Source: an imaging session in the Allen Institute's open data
# A band of visual cortex that goes quiet when the mouse stops to answer

About a quarter of a millimetre below the surface of this mouse's primary visual cortex lies a band of neurons that are active even in front of a blank screen. Some of them fire mainly between pictures, and carry a slowly changing trace of what has just been shown. When the mouse notices a change and stops running to report it, activity falls at every depth, and most of all in this band, which goes quiet for up to two seconds. Just 40 µm higher sits a very different population, which is 30 ms faster, marks both the start and the end of each picture, and is much less affected by the stop.

These differences emerged from one session in one animal. The same session caught a learner's blind spot: one picture whose arrival the cortex registered and the mouse almost always ignored.

## The column and the task

Primary visual cortex receives the eye's signals through the thalamus, chiefly in layer 4. Layer 4 drives layers 2 and 3 above it, and layer 5 below sends much of the output. Inhibitory neurons and inputs related to movement and arousal adjust each step.

Here a six-month-old female mouse expressed the calcium indicator jGCaMP8s in neurons generally, concentrated in their cell bodies. Excitatory and inhibitory cells are therefore mixed. Eight planes, each 400 µm wide, were imaged at depths from 48 to 328 µm, giving 3,384 cell bodies. Activity is expressed as percentage brightening over baseline (ΔF/F), and differences in it as points. Each plane was sampled about ten times a second, but thousands of flashes falling at different moments between samples reveal much finer average timing.

Layers were not marked. Cell bodies were sparse at 48 µm, smallest at 204–243 µm (about 10 µm across) and larger at 328 µm (12.5 µm). My working guess is that 86–167 µm is layer 2/3, that 204–282 µm spans layer 4 and its upper border, and that 328 µm reaches layer 5, although those layers usually lie deeper.

The mouse was at the training stage that introduces natural pictures. For an hour, one of eight pictures flashed for 250 ms, followed by 500 ms of grey, over and over. A lick within 750 ms of a change of picture earned water. Five minutes of grey came before and after the task, and a film ended the session.

She ran for 93% of the task, at a median 62 cm/s, and braked hard to lick. She cut short 147 of 502 trials by licking early. Otherwise she licked on only 2 of 43 sham changes, and earned water on 148 of 307 real ones. That score understates what she saw. In 55 of the 159 misses she licked within 1.5 s, and the faster she was running, the later she licked (rank correlation 0.59). Below, a "reaction" means either a lick or a sharp brake.

## Two neighbouring sheets keep different time

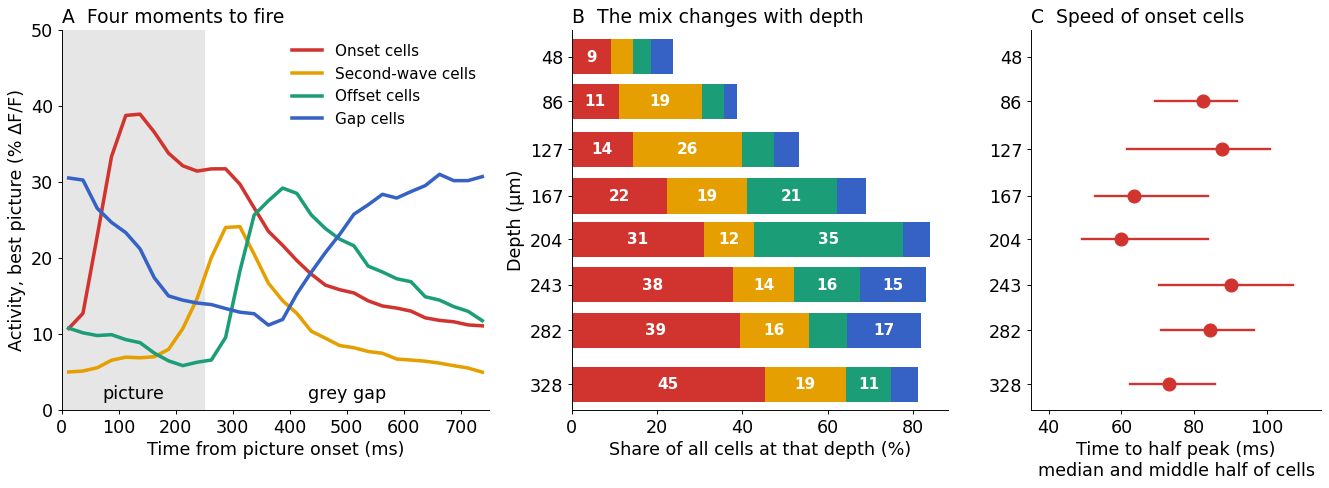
While the mouse ran steadily past repeated pictures, 69% of cells followed at least one picture with a rise that held up in separate trials. Fewer than 0.1% did so when flash times were scrambled. The share grew from 24% in the top plane and 39% at 86 µm to over 80% from 204 µm down.

Cells can be sorted by when their activity climbs most steeply. Onset cells (28% of all cells) climb about 60 ms after the picture appears. Second-wave cells (17%) climb at about 240 ms. Offset cells (15%) climb about 60 ms after the picture disappears. Gap cells (9%) wait until the screen has been grey for about 200 ms. The later groups blend into one another, so these are descriptions of timing and need not be cell types.

The plane at 204 µm specialised in sudden events. Its onset cells reached half their peak in a median 60 ms, the fastest in the column, and had fallen to 43% of peak by the end of the picture. Offset cells made up 35% of this plane, against 21% and 16% in the planes on either side and 5% at 86 µm. They really did follow the picture's end: some flashes happened to last 33 ms longer than others, and offset cells then fired 31 ms later.

At 243 µm, onset cells took 90 ms and still held 63% of their peak at the end of the picture. Gap cells made up 15–17% of the planes at 243 and 282 µm, and no more than 7% of any other. The 30 ms step is not a scanning delay, because a faint trace of screen light marked the same instant in every plane. Removing the glow of surrounding tissue more strictly left the depth pattern intact.

The visual thalamus is known to carry both transient and sustained signals. A plausible explanation is that fast, transient inputs dominate the upper sheet and slower, sustained ones the lower. The inputs were not recorded, so this remains a guess.

## The upper layers respond mostly on a second wave

A simple relay would have layer 2/3 firing just after layer 4. For repeated pictures, that described a minority of the upper cells. At 86 and 127 µm, about half of the responsive cells were second-wave cells and fewer than 30% were onset cells. At 204 µm only 14% of responsive cells belonged to the second wave.

Through much of the column, mean activity peaked near 110 ms, dipped near 200 ms and peaked again near 300 ms. Second-wave cells began rising at about 200 ms, with the picture still on, so its disappearance cannot be their trigger. It did shape them, since longer flashes prolonged and enlarged the wave.

A new picture brought the upper layers in early. At 127 µm the mean first-wave response was 0.5 points for a repeat and 4.0 for a change. At 204 µm it was 3.1 and 5.7. These means set rising cells against falling ones. Among cells that a picture drove strongly, repetition left 37% of the early response at 127 µm and 68% in the fast sheet.

Excitation, followed by inhibition and then a rebound, would produce this sequence. The spacing of the two peaks matches the 5 Hz oscillation that familiar stimuli evoke in mouse visual cortex (Gao, Lim and Chubykin, 2021, Journal of Neuroscience). One session cannot show whether training created it here.

## Stopping to answer quiets the lower sheet most

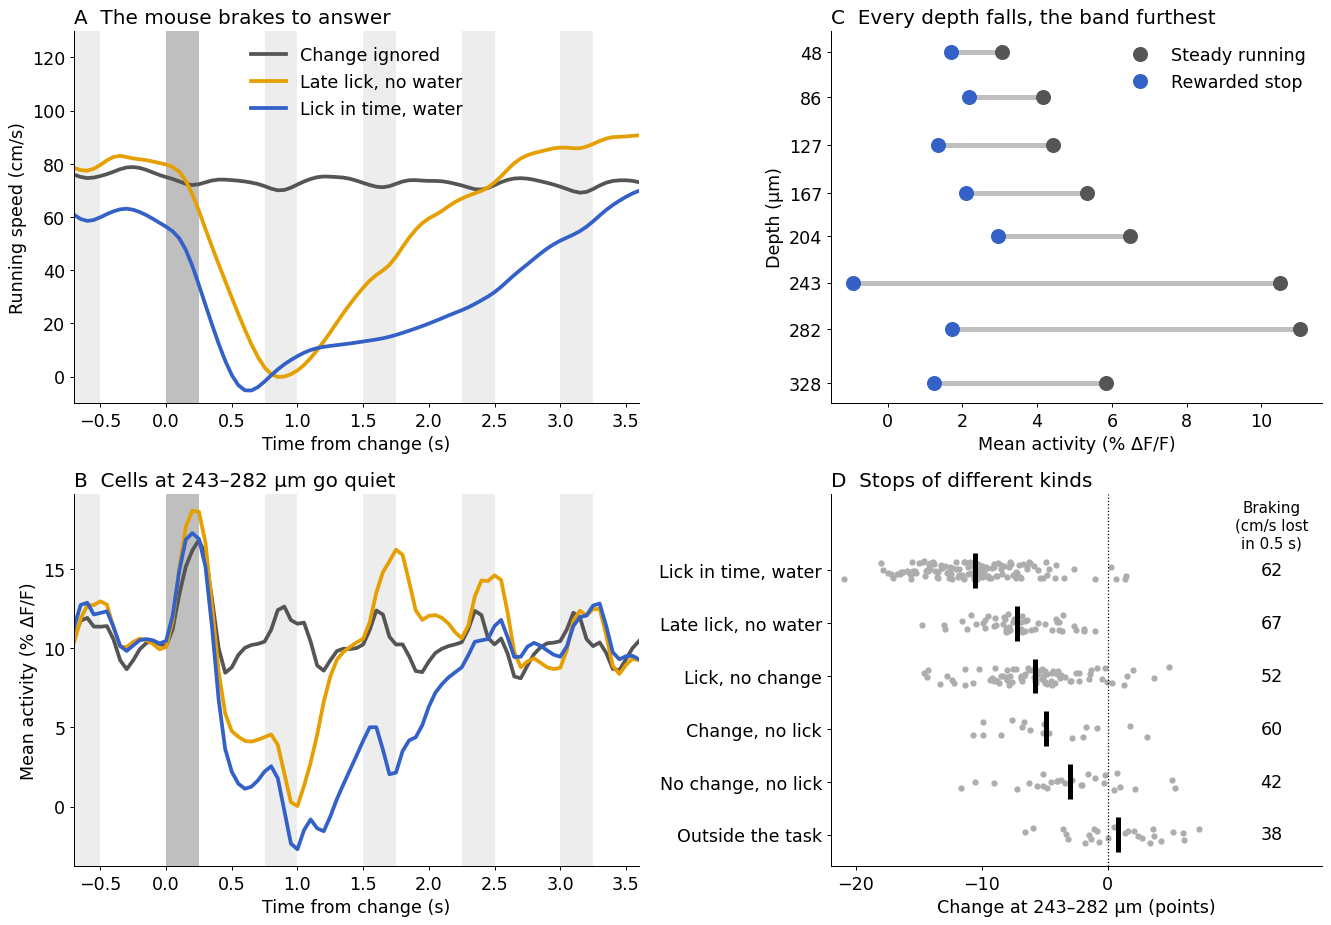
When the mouse answered a change correctly, the burst of visual activity was followed by a collapse. At 243–282 µm, mean activity fell from 11% before the change to about zero between 0.5 and 1.25 s after it. Over that interval it was down in every one of the 131 rewarded trials that began with her running and not licking. The fall was under way by 0.4 s, before the typical reward at 0.6 s. It was deepest at 1 s and over by about 2.4 s.

During the flash after a rewarded change, 81% of cells at 243 µm and 66% at 282 µm were reliably at least five points below their usual level for that picture. The figures were 34% at 204 µm, 39% at 328 µm and 9% at 86 µm. Only 3% of all cells were excited that much, and these were commonest in the fast sheet, at 9%.

The band stood out partly because it had most to lose. At 243 µm, 88% of cells usually sat five points above baseline, against 17% at 86 µm. Counting falls of any size, 61% of the whole column was reliably suppressed. Estimated firing dropped by about two-thirds at 243 µm, by 40–45% at both 282 and 127 µm, and by only a fifth in the fast sheet.

The change of picture did not cause the collapse. After 68 changes that she ran straight through, the band moved by just 0.1 points. Water was not required either. Measured around the moment of braking, activity fell 11 points with a rewarded lick, 7 with a late, unrewarded lick and 6 with a mistaken lick when nothing had changed. It fell 5 points when she braked at a change and never licked.

Loss of running can account for much of this. In 27 stops during the task with neither a change nor a lick, the band fell 3 points, and it fell 5 in the ten that reached a standstill. Flashes without licking found the band at 6% when she moved slower than 15 cm/s, and at 11% above 30 cm/s. Its dependence on speed, measured away from changes and licks, predicted 6 of the 7 points lost with a late lick and 6 of the 11 lost with a reward.

Speed was not the whole story, since 26 spontaneous stops during the grey screen or the film produced no fall (+0.8 ± 0.7 points, mean and standard error). Those stops were gentler than answers, however, shedding 38 cm/s in half a second against 52–67. Some stops during the task may also have been abandoned answers, so hard braking and answering cannot be cleanly separated.

A mechanical jolt fits poorly. The plane at 127 µm was scanned at the same instant as the one at 243 µm, yet fell less than a third as far, and its quietest cells barely dimmed. Nor had she shut her eyes, since the first wave still identified the picture in virtually every trial. The loss was also selective. Offset cells kept 87% of their usual response and onset cells at 167–204 µm kept 58%. Onset cells in the lower sheet kept 34%, and second-wave cells less than a fifth.

My guess is that an abrupt stop withdraws a steady excitatory drive, and that drinking deepens the loss. A candidate is known: mouse thalamus supplies a rhythmic input near 60 Hz that is strongest in layer 4, grows with running and is suppressed by visual contrast (Saleem and colleagues, 2017, Neuron). Local inhibition could do the same job. Pupil size and gaze were not available, and either could differ between an answer and an idle stop.

## Gap cells carry the recent past

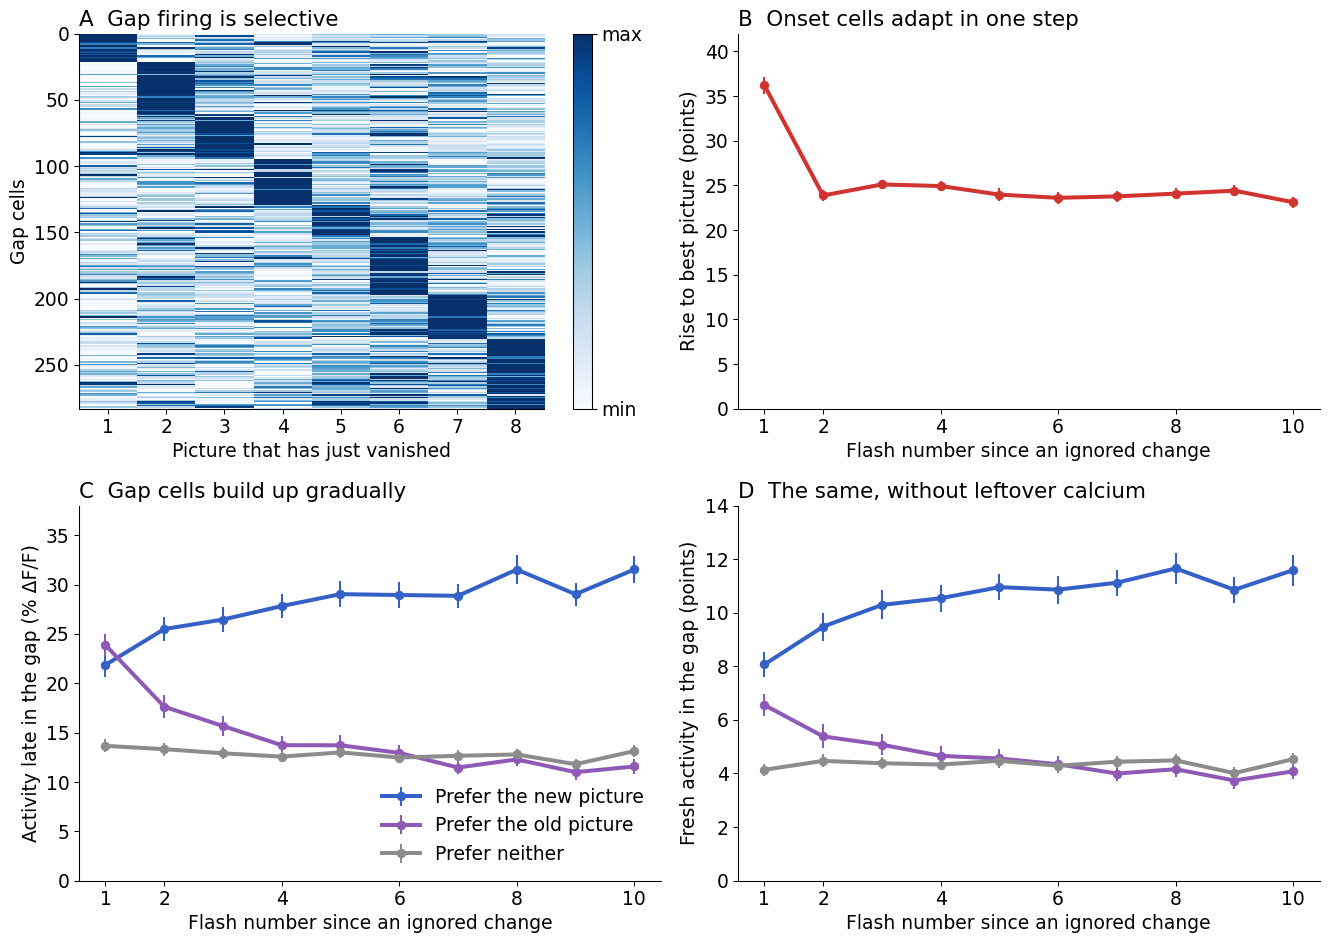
The nearly 300 gap cells were selective for a picture that was no longer there. Late in the grey interval they reached 30% after their preferred picture, against 11% after the others and about 10% on a long blank screen. They were therefore doing more than returning to rest. Their activity in the last tenth of a second of the gap identified the preceding picture in 97% of held-out flashes. A lingering calcium signal from the flash cannot explain their selectivity, because these cells fell during the picture and rose afterwards, and the rise alone identified it in 82%.

Repetition affected onset cells and gap cells in opposite ways. This is clearest after ignored changes, when no braking intervened. Onset cells rose by 36 points on the first flash of their preferred picture and by 24 on the second, and then stayed level. Gap cells climbed from 22% after the first flash to 31% after the tenth, about seven seconds later. The climb remained when calcium left over from earlier firing was discounted. Gap cells that preferred neither the old nor the new picture stayed near 13%, so this was no general rise in arousal or expectation.

The old picture left a fainter trace. In the first gap after a change, cells preferring it were still about as bright as those preferring the new one, 24% against 22%. Part of that was leftover calcium. With its usual decay discounted, they had already been overtaken, though they stayed above the cells that preferred neither. On the same footing, and across all changes, the whole column's gap activity identified the old picture 32% of the time in the first gap, 28% in the second and 19% in the third. Chance was 14%. The strength of this trace is uncertain, since the first figure ranged from 21% to 66% with the decay assumed.

Late, stimulus-selective activity after a flash is known in this area (Funayama and colleagues, 2015, PLoS Biology). VIP inhibitory neurons also ramp up between familiar pictures in this task (Garrett and colleagues, 2020, eLife), and some gap cells may be of that kind. The picture selectivity and slow accumulation suggest something like an afterimage, in which adaptation to a pattern makes plain grey act as a stimulus. Against the simplest version, an inverted copy of the onset pattern identified the vanished picture at about chance. Whether the mouse uses this trace as a memory is unknown.

## The cortex registers a change that the mouse ignores

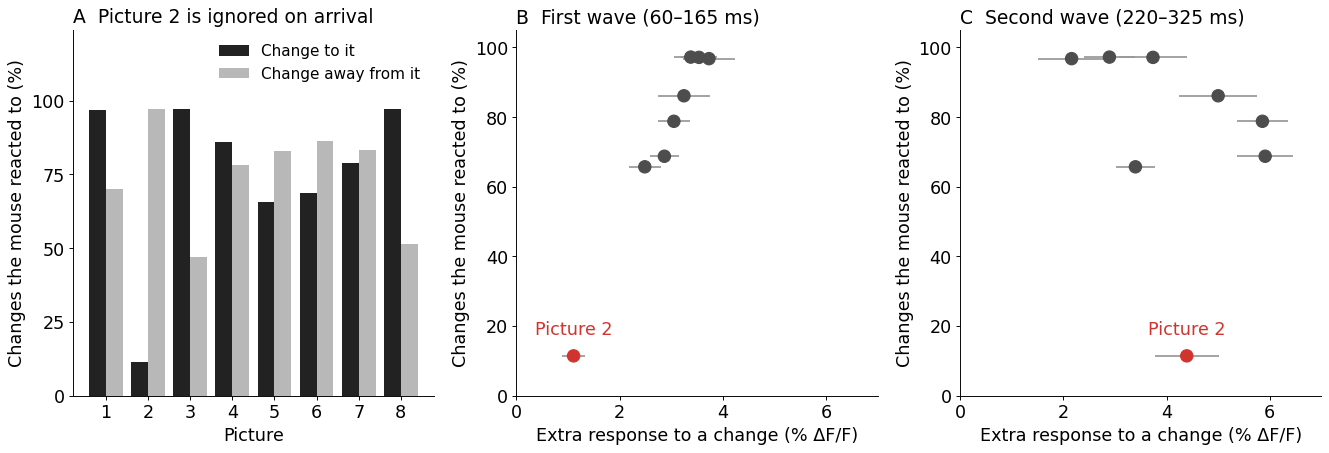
Among changes that found her running and not licking, one picture, called picture 2 here, drew a reaction on only 4 of 35 arrivals. Its departure drew a reaction on 35 of 36 occasions, and changes among the other pictures on 166 of 202. She could evidently tell it from the rest, but acted on the difference in only one direction. The blind spot was present in both halves of the session.

The information was available in the column. A readout of first-wave activity, tested on trials it had not seen, flagged 94% of the changes she reacted to and 84% of those she ignored, while mistaking 6% of repeats for changes. It caught at least 25 of the 31 ignored arrivals of picture 2.

What picture 2 lacked was a large early surge. Between 60 and 165 ms, its arrival raised mean activity only 1.1 points more than its repeats did, against 2.5–3.7 points for the other pictures. Across the eight pictures, this extra response tracked her reaction rate closely (rank correlation 0.90, or 0.86 without picture 2). The extra response in the second wave did not (−0.45), and picture 2 had an ordinary one.

One guess is that she was responding to a sudden increase in total activity, more than to which cells were active. That would fit experiments in which inhibiting visual cortex impairs the detection of contrast increases and disinhibiting it helps (Cone and colleagues, 2019, eNeuro).

The evidence has limits. There are only eight pictures, and this was the best of several measures. The relation was 0.62 if the response to repeats was not subtracted, and 0.55 if each change was compared with the flash she had just seen. For a given picture, the first wave was larger on a trial with a reaction than on one without only 63% of the time, where chance is 50%. Once running speed and the previous picture were allowed for, the second wave predicted single trials about as well. This patch of cortex also sees only part of each picture.

## A blank screen is an active state

The lower sheet stood out even with no pictures. During the long grey periods, with the mouse running, cells at 243–282 µm averaged about 8%, twice the level at any other depth. Noisier signals in those planes may inflate that figure, but their fall to zero during answers suggests that much of it is real firing.

Pictures could take this activity away. In 19% of all cells, at least one picture held activity five points or more below its level in both grey periods. The share rose with depth, from 8% at 86 µm to 25% at 243 µm and 37% at 328 µm. Among gap cells it was 40%. Deep cells can therefore signal a picture by firing less. A standing drive gives inhibition something to act on, but cannot be the whole reason, since the deepest plane averaged only half the band's level on grey.

Spontaneous fluctuations bore only a faint imprint of picture preference. With running and column-wide swings set aside, the most similarly tuned pairs had a correlation of 0.014 on the grey screen before the task, and the most oppositely tuned pairs −0.010. After the task the values were much the same, 0.018 and −0.011. Across pairs, spontaneous coupling resembled shared flash-to-flash variability (correlation 0.28) far more than shared tuning (0.08), though both exceeded chance. The inputs that make cells fluctuate together may differ from those that set their preferences, but eight pictures are a narrow test of tuning, and coupling itself agreed only modestly between the two grey periods (0.27).

Distance mattered a little. Cells in adjacent planes that lay within 25 µm of each other sideways had a spontaneous correlation of 0.016, which fell to about zero by 100–150 µm. Stricter removal of the surrounding glow halved that value. Similarity of tuning was only 0.04 for such neighbours and 0.02 at 200–300 µm.

Picture preferences were thus almost fully intermingled across this patch of cortex, while timing and sensitivity to the mouse's actions changed sharply over 40 µm of depth. Whether that boundary separates molecular cell types or two kinds of thalamic input is the main question this column leaves open.

